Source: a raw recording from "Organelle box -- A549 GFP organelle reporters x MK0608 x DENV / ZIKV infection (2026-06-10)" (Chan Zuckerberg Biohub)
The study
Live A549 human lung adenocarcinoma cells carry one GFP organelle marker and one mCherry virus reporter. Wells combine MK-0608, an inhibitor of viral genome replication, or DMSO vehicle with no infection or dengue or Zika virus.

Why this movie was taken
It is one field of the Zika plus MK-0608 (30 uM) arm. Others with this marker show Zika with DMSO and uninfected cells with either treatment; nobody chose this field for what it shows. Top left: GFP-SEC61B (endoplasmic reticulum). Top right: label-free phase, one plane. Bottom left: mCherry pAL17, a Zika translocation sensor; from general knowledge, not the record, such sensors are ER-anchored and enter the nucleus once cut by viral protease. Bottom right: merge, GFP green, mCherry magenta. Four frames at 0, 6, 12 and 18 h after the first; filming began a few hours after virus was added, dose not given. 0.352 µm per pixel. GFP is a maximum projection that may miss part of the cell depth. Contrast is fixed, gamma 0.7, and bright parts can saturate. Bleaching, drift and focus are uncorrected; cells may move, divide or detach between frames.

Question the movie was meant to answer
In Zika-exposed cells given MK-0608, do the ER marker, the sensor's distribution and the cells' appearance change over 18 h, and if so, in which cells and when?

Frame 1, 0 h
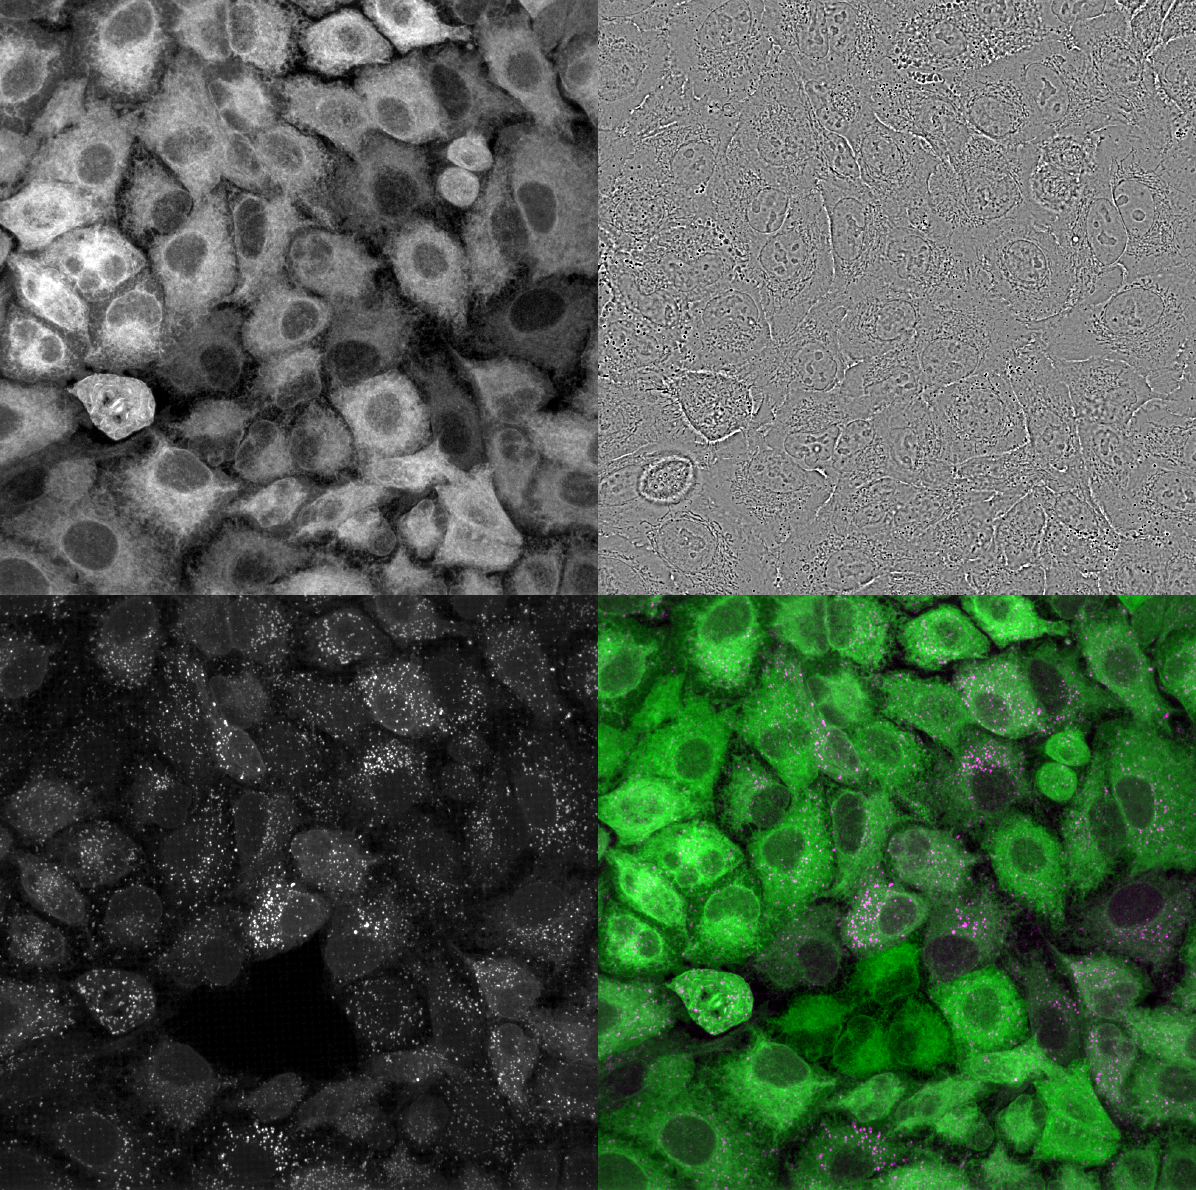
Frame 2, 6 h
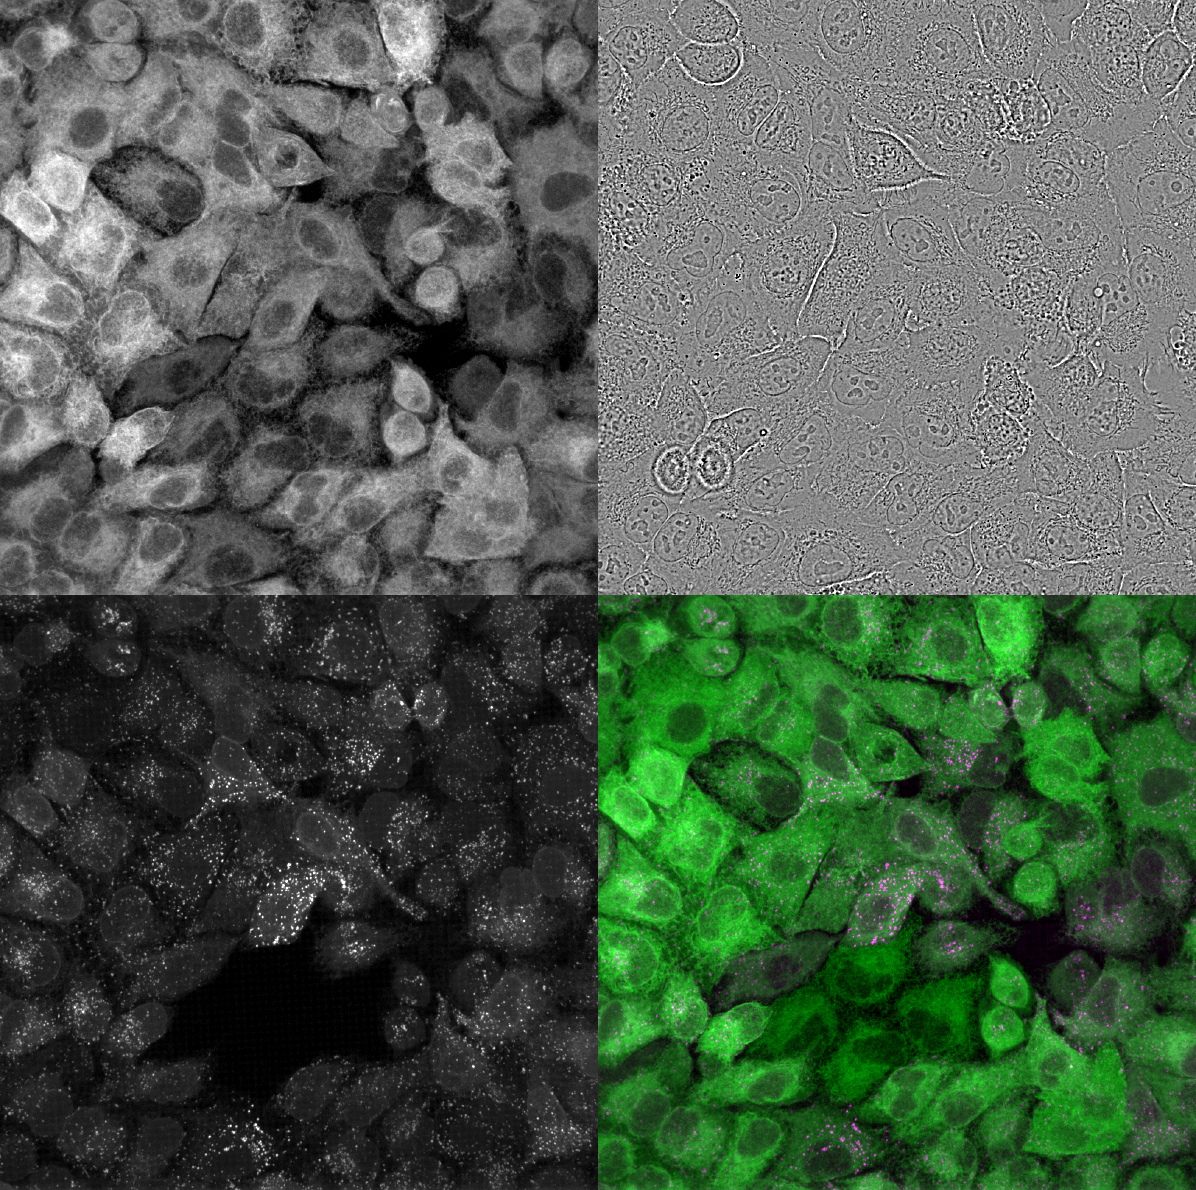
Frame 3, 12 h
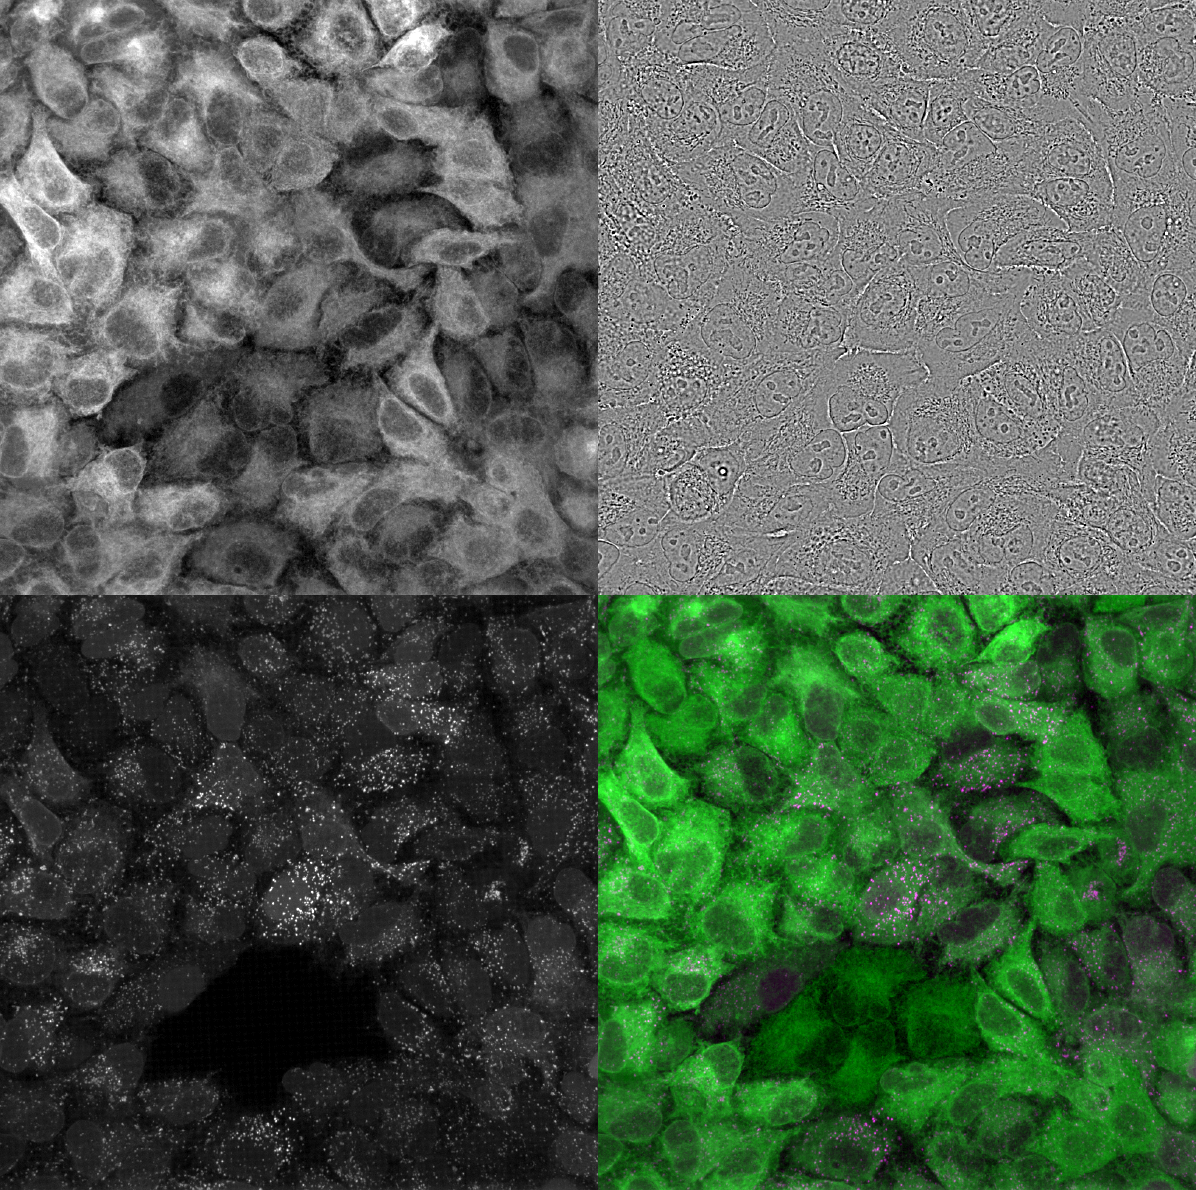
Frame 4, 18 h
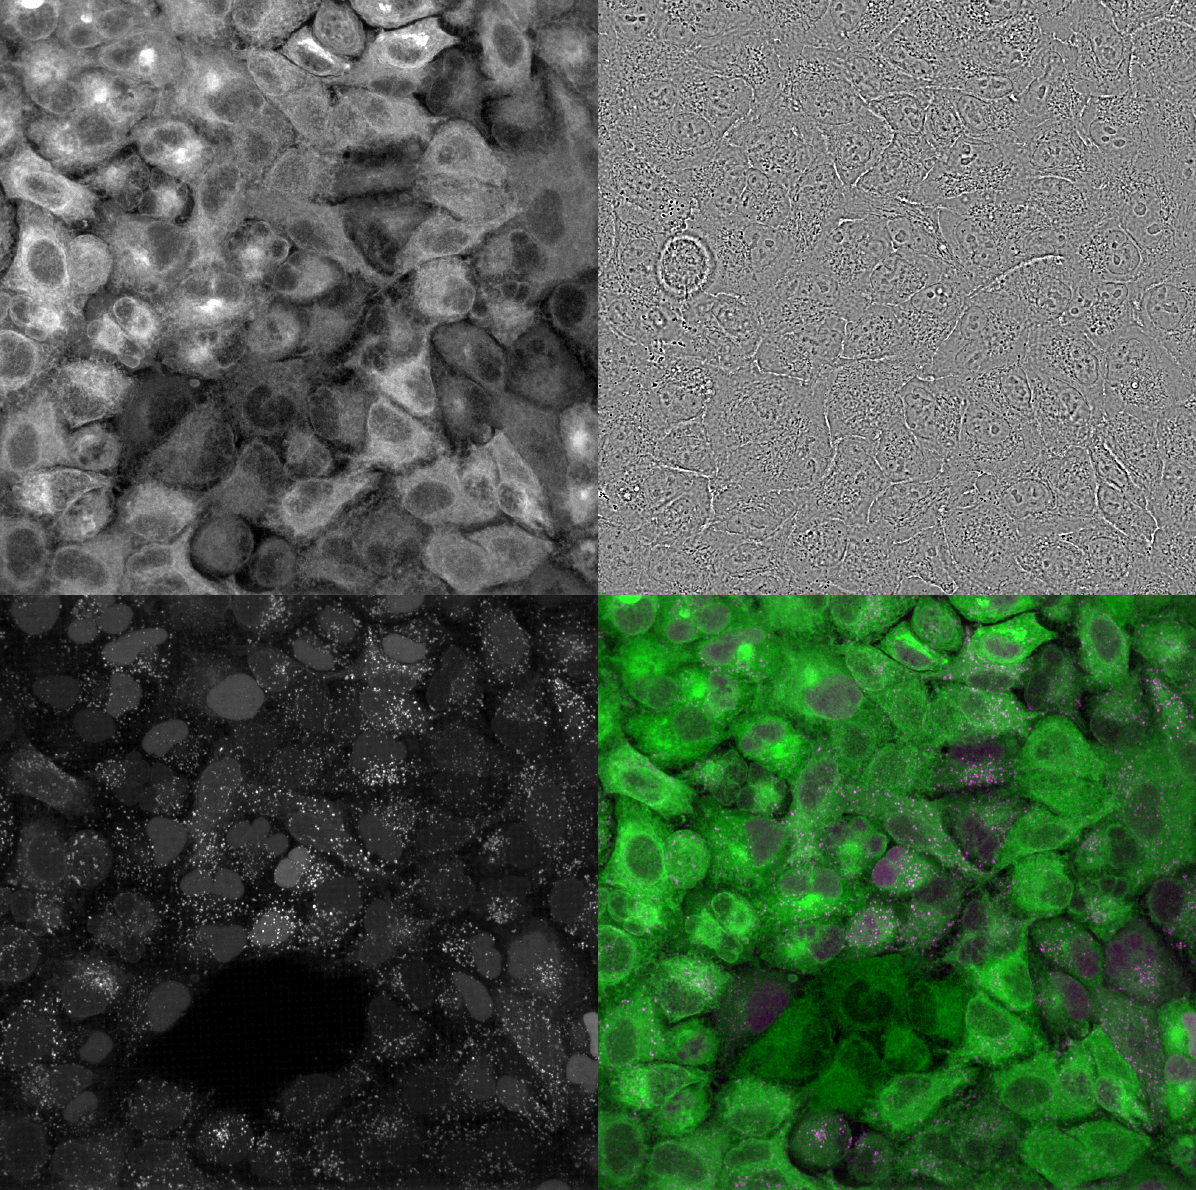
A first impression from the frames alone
Under MK-0608 the response appears late and then abruptly, and its median lags more than its first appearance. The frames show an almost quiet sheet through 12 h, then many sensor-filled nuclei and dense juxtanuclear ER within one 6 h interval. By the recorded scores, median nuclear sensor reaches about 1.0 only at 18 h here, a level Zika-DMSO reached at 6 h. The first clear positives lag by about 6 h, so the population lag may be nearer 12 h. A uniform slowing of replication is one explanation. Others are drug escape in a subset of cells, fading intracellular drug triphosphate, or local second-round infection. These differ in whether each cell, once started, proceeds at normal speed. Established knowledge: viral RNA must be amplified before protease is abundant. The choice among mechanisms is inference.

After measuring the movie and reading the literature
Zika signs appear hours later with drug
In the single drug-treated well, 56 of 114 measured cells showed Zika's signature by 18 h, a level the single untreated well passed roughly 8 to 13 hours earlier, and whether the drug caused that delay is untested because there was one well of each.

What cannot be tested comes first: there is one well per arm, and virus dose and infection time are not recorded, so the drug as cause is inference.

Zika makes a protease that frees the mCherry sensor to enter the nucleus (general knowledge), and it gathers ER into a dense perinuclear mass (PMC10754076). Both appear late in the drug well. Filled nuclei were 0/59, 0/69, 5/76 and 56/114 at 0, 6, 12 and 18 h in three drug fields; 0/34, 19/46, 50/66 and 67/80 in two DMSO fields; and 0 of 99 in one uninfected drug-treated field. ER clumps reached 20-33 per drug field at 18 h, against 34-35 per DMSO field at 6 h and at most 9 uninfected. The late response is seen, in 3 of 3 drug fields.

Two parts of the first reading fail. The rise is no steeper than DMSO's: 41 points, against 41 and 35. The median is not shown to lag more than first appearance. The 6 h figure is the frame spacing, and in the two fields where early and late lags can both be measured they are 10.2 and 10.4 h, and 10.6 and 8.0 h. Fraction-matched lags at 18 h span 8.0-13.1 h. Against my own number, counting positives per area cuts one field (D4_10) to as little as 2.3 h, so the size of the delay is uncertain.

Could processing produce this? GFP is a maximum projection, which can blur ER clumps, and the mCherry projection is not stated. Display gamma was undone; mCherry saturation is under 0.1% in the main movie. The same processing leaves 0 of 99 uninfected nuclei filled, so it does not create the filling. Six-hour frames do limit timing, and incomplete segmentation can inflate fractions.

Best explanation: partial or temporary block of replication, about 70%. Published EC50s of 1.3-20 uM allow breakthrough at 30 uM, though 11 uM nearly abolished antigen in Vero. Starting density does not explain the two sparser fields, but this field is densest and slowest. Positives are not clustered in 3 of 3 drug fields, at low power.

Pace after onset: 5 drug-well cells rose a median 1.48-fold in 6 h, 13 DMSO cells 1.49-fold; the ratio's interval is 0.84-1.33. Slowing before onset, fading drug and a normal later pace remain open.

Nearest known work is PMC4862633: same drug and virus, without single-cell onset timing in the passages read. What is left as new is small: the timing of breakthrough cell by cell in A549.

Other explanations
Forms of a drug effect, shares of that explanation:
1. Uniform slowing: not excluded (about 40%). A slower phase before the sensor threshold gives late onset, and with unknown infection time a shift and a stretched time axis both fit four frames. Against, weakly: normal later rise in 5 cells.
2. Fading drug triphosphate: fits late onset and normal later pace; no drug measurement (about 25%).
3. Escape in a subset: a small fixed subset is unlikely with 56/114 positive at 18 h, but filming ends before any plateau (about 15%).
4. Local second-round infection: positives are not clustered in 3 of 3 drug fields (same-class among 3 neighbours 0.54 v 0.54, 0.51 v 0.48, 0.55 v 0.53; p 0.34-0.55). Low power; 1 of 2 DMSO fields gave p 0.04 (about 10%). The remaining 10% is unassigned.

Not a drug effect:
5. Lower virus input, staging or well position: about 25-30%, cannot be tested with one well per arm.
6. Imaging, toxicity or sensor leak as sole cause: under 3%; 0 of 99 uninfected drug-treated nuclei.

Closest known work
Nearest: PMC4862633 (opened in passages). Same compound (7DMA) and virus: EC50 1.3-20 uM, 11 uM nearly abolishes antigen in Vero, RNA onset 10-12 h, addition can wait to ~10 h, delayed disease in mice. Differs: no single-cell timing of onset under drug in the passages read. Left as new: only the timing of breakthrough seen cell by cell in A549.

PMC9640912 (opened in passages): ER-anchored sensor plus ER marker, DENV in U2OS, translocation from ~8 h, half-maximum ~14 h, ER expansion. Same kind of readout; no antiviral timing found.

PMC10754076 (opened in passages): Zika concentrates ER perinuclearly, in step with viral RNA from 16 h. Same ER clump; no MK-0608 timing found.

PMC12336820 (opened in passages): dual protease reporters with half-times; no MK-0608 passage found.

PMC8100109 (opened in passages): model of single-cell poliovirus imaging with polymerase inhibitor 2'-C-meA; fitted kinetics change. Same idea, different virus and compound. Its source data paper was not opened.

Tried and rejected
MCherry-only segmentation took in whole cells even when uninfected; dropped, only its coverage values kept. First ER clump counter fired on gaps (14-52 per drug field at 0 h); replaced. Automatic linking missed 9 of 25 cells (one the false speckle) and gave unsure D4_10 links; drug-well cells were re-measured by hand, and the 13 linked DMSO cells re-measured the same way. Patch search for same-well overlap gave NCC 0.71-0.75 with no known-overlap control, so overlap is not ruled out. A single '10 h rigid shift' headline was withdrawn: per-field values spread too widely. Clumps per positive nucleus not claimed.

